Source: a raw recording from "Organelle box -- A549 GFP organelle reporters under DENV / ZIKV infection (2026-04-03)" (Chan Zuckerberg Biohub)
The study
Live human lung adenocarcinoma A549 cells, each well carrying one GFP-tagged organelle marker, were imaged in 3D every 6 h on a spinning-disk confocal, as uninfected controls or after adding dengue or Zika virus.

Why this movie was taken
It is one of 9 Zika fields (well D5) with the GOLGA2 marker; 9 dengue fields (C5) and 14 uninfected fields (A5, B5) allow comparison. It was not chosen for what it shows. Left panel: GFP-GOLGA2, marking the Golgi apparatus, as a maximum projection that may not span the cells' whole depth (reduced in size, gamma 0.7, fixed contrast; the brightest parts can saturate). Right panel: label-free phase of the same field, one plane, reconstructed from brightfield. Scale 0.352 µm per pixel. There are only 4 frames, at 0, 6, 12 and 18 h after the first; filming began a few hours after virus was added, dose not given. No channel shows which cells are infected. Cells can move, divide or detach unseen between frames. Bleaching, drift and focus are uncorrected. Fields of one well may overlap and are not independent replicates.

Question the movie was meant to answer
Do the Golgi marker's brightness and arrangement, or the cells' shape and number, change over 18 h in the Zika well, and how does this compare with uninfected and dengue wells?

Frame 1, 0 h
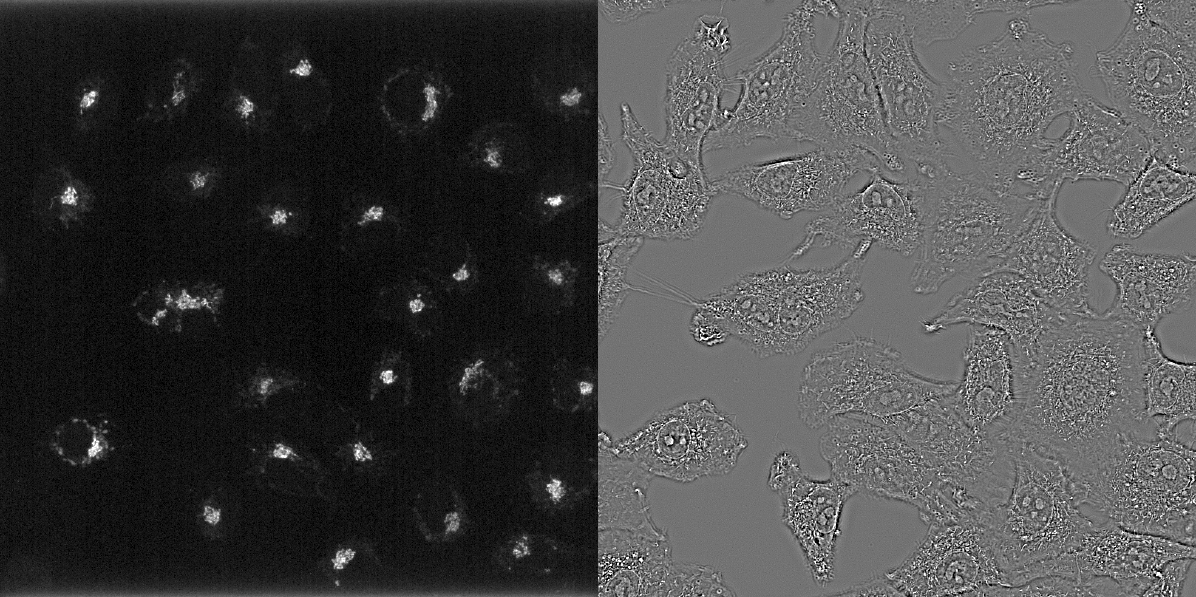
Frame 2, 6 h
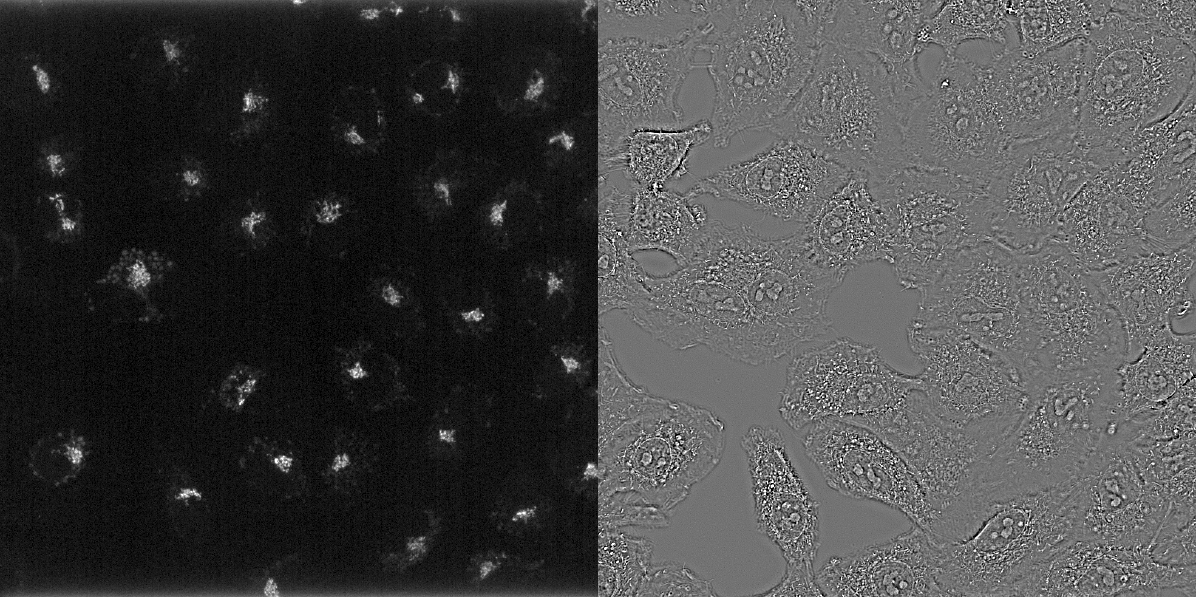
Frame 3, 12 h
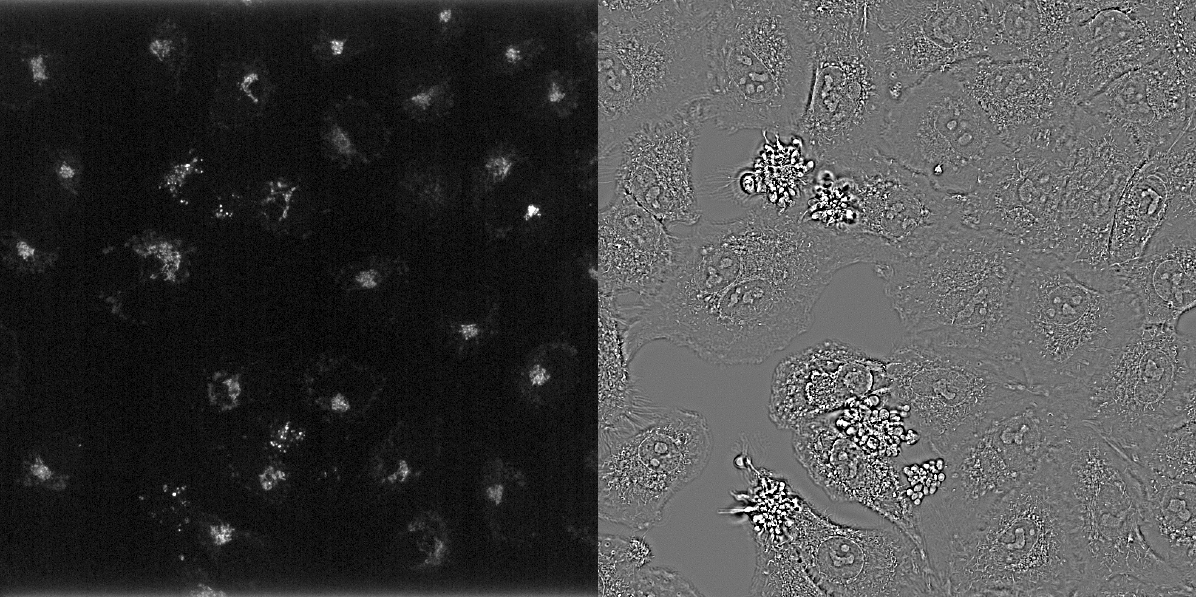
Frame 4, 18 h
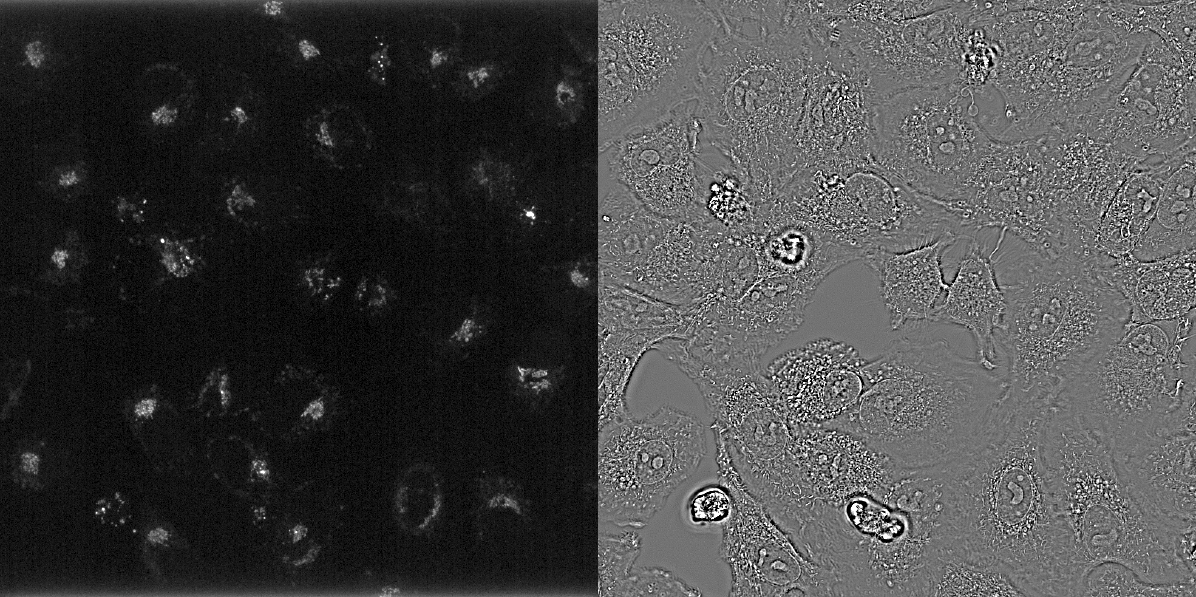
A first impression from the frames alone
Golgi rearrangement and death look uncoupled: probable dying cells had compact Golgi beforehand, while cells with altered Golgi lived on. Seen: at least two corpses at 12 h lie where spread cells with one compact GOLGA2 cluster stood at 6 h. The living cells with an open ring or a haze of GOLGA2 at 12 h are mostly still attached and spread at 18 h. Established: caspases cleave several golgins during apoptosis, so fragmentation can follow commitment to death. Inference: slow unwinding or dimming of the Golgi may be a separate, tolerated response, perhaps in productively infected cells, whereas death strikes cells with intact Golgi, perhaps by strong innate signalling or as bystanders. If so, Golgi shape would not predict which cells die. Limits: 6 h gaps, few cells, and matching by position only.

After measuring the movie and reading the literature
Golgi shape and cell death: no proven uncoupling
In this Zika-treated field about four cells that probably died had looked ordinary six hours earlier and up to five with an opened Golgi lived on, but so few cells with such uncertain matching fit pure chance, so Golgi shape is neither shown to predict death nor shown not to.

The finding proposes that Golgi rearrangement and death are uncoupled in Zika-treated A549 cells. The decisive tests, infection status, caspase activity and dense time sampling, cannot be run here; the one that can, death against prior Golgi shape, is null.

Corpse-like bodies are real. The main field has none at 0 and 6 h and five blebbed objects, about four cells, at 12 h. Two other Zika fields and one dengue field accumulate such objects by 18 h; two uninfected fields have few. GOLGA2 inside them is scattered puncta. Apoptosis is inferred from shape.

The pattern described is partly there. Four 6 h cells plausibly became the corpses and all were compact (Rg 2.1-2.6 um), but only one of the links is clear; the largest corpse lies nearest an open-Golgi cell, which I judge to have survived. Five ring or haze cells at 12 h have attached counterparts at 18 h.

The inference does not follow. At 6 h, 27 of 32 cells were compact, so four random cells would all be compact 49% of the time. Deaths were 4/27 compact and 0/5 open (p=1); open-cell death could still reach 45%, and 29 open survivors would have been needed. In ZIKV_2 three linked precursors had Rg 3.5-4.0 um, including one that was compact at 6 h and loosened by 12 h. That shows loosening can come before death, but these cells are no more open than their neighbours (median 3.97), and one may be mitotic. Pooling both fields over several cut-offs and link choices gives no excess or deficit of open deaths (P 0.20-0.97). Against my null reading, precursor Rg leans low in the main field (P=0.19), dim-ring cells survive in ZIKV_2, and DENV_0 gives one compact precursor.

Open Golgi is common without virus (19-58% in two uninfected fields, 16-30% in the main field), although ZIKV_2 reaches 72% and main-field brightness falls more than in the stable control; bleaching and focus are uncorrected. The maximum projection could disguise Golgi shape, and the 6 h gap alone could yield 'compact then dead'.

The nearest known work, PMC5850402, followed Zika-reporter A549 cells and found death mainly in infected cells, against the bystander idea. GM130 rearrangement by Zika is published (PMC8648732, PMC8699624). No source paper exists, and none found scored Golgi shape before death.

Verdict: the cells described are partly confirmed; uncoupling is not supported, nor is its opposite.

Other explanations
1. True uncoupling, Golgi opening as a tolerated response and death from intact-Golgi cells (about 10%). For: 4 preferred precursors compact, 5 altered cells alive, dim rings persisting. Against: no statistical signal; one ZIKV_2 cell loosened before dying.
2. Golgi loosening precedes death (about 10%). For: the ZIKV_2 cell; 3 of 3 ZIKV_2 precursors open at a 3.4 um cut, Fisher p=0.25; nearest-distance link of the large main corpse to an open cell. Against: vanishes at other cut-offs.
3. Uninfected bystanders dying with normal Golgi (about 5%). Against: in A549 cells with a Zika reporter, under 10% of uninfected neighbours died (PMC5850402).
These concern parts of the observation and may be added to any of the above:
4. Ring or open Golgi is baseline A549 variation. For: open fraction of living cells 0.19-0.58 in two uninfected fields, 0.16-0.30 in main; rings exist at 0 h and dim rings in uninfected wells. Against: ZIKV_2 rises 0.52 to 0.72, above any uninfected frame, and main rises 0.16 to 0.30; main peak brightness falls 548 to 303, uninfected2_0 only 573 to 535. A real viral effect, bleaching and focus are not separated.
5. Mitosis scatters the Golgi: main 18 h pair (320,280)/(370,290), smooth rounded DENV and uninfected cells.
6. Identity swaps.

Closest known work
Nearest, PMC5850402 (opened by passages): A549 cells with a live Zika protease reporter; over 50% of infected cells died within 16 h of reporter activation, few uninfected neighbours did. Same cells, virus and single-cell fates; no Golgi marker. Left as new would be Golgi shape before death, which these data do not settle.
PMC8648732 (opened by passages): DENV and ZIKV expand or disperse GM130 staining at 48 h in fixed vertebrate and mosquito cells. Same marker; no fates.
PMC8699624 (opened by passages): in Zika-infected cells GM130 Golgi lies at the core of and around a viroplasm at 24 h. Fixed; no fates.
PMC13288479 (opened by passages): asymmetric Zika replication clusters/aggresomes in A549 delay death pathways. Nearest to 'tolerated rearrangement', but not a Golgi readout.
PMC4635215 (opened by passages): review; golgins are caspase substrates, Golgi stress may be corrected, complete disassembly accompanies apoptosis.
PMC7349056 (opened by passages): Zika-infected A549 cells show shrinkage and blebbing; RIG-I loss increases death.
PMC6992570 (not opened; abstract only): HSV-1, Golgi damage linked to apoptosis, the opposite coupling.
No paper scoring Golgi shape before death in individual Zika-infected cells was found in 8 searches.

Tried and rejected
My first draft said ZIKV_2 contradicts the finding in 3 of 3 cells. The added test showed those precursors are no more open than their neighbours and depend on the cut-off, so I withdrew that.
Phase correlation failed to register frames; drift comes from seven hand-checked survivors, residuals up to 54 px. A low texture threshold (SD>45) counted granular cells as corpses; SD>68 was used but still flags some granular, mitotic or vacuolated cells, especially in DENV_0.
Projection and processing: the maximum projection flattens depth and may miss part of the cell, so it can make a Golgi seen end-on look compact or ring-like, hide GFP in rounded cells that leave the stack, and overlay a corpse on a living cell, e.g. 18 h (190,248). Gamma, fixed contrast and saturation affect brightness more than the gross shapes; intensities were made linear approximately. The blebbed bodies are in a single phase plane and are not made by the projection. The 6 h spacing could itself have produced 'compact then dead'.
Rg is inflated by merging neighbours or edge background ((438,550), Rg 8.4) and misses dim haze. Uninfected1_6 dims at 6 h only (635, 301, 538), probably focus. ZIKV_7 precursors could not be linked. One unblinded observer made the links; fields of a well are not independent.

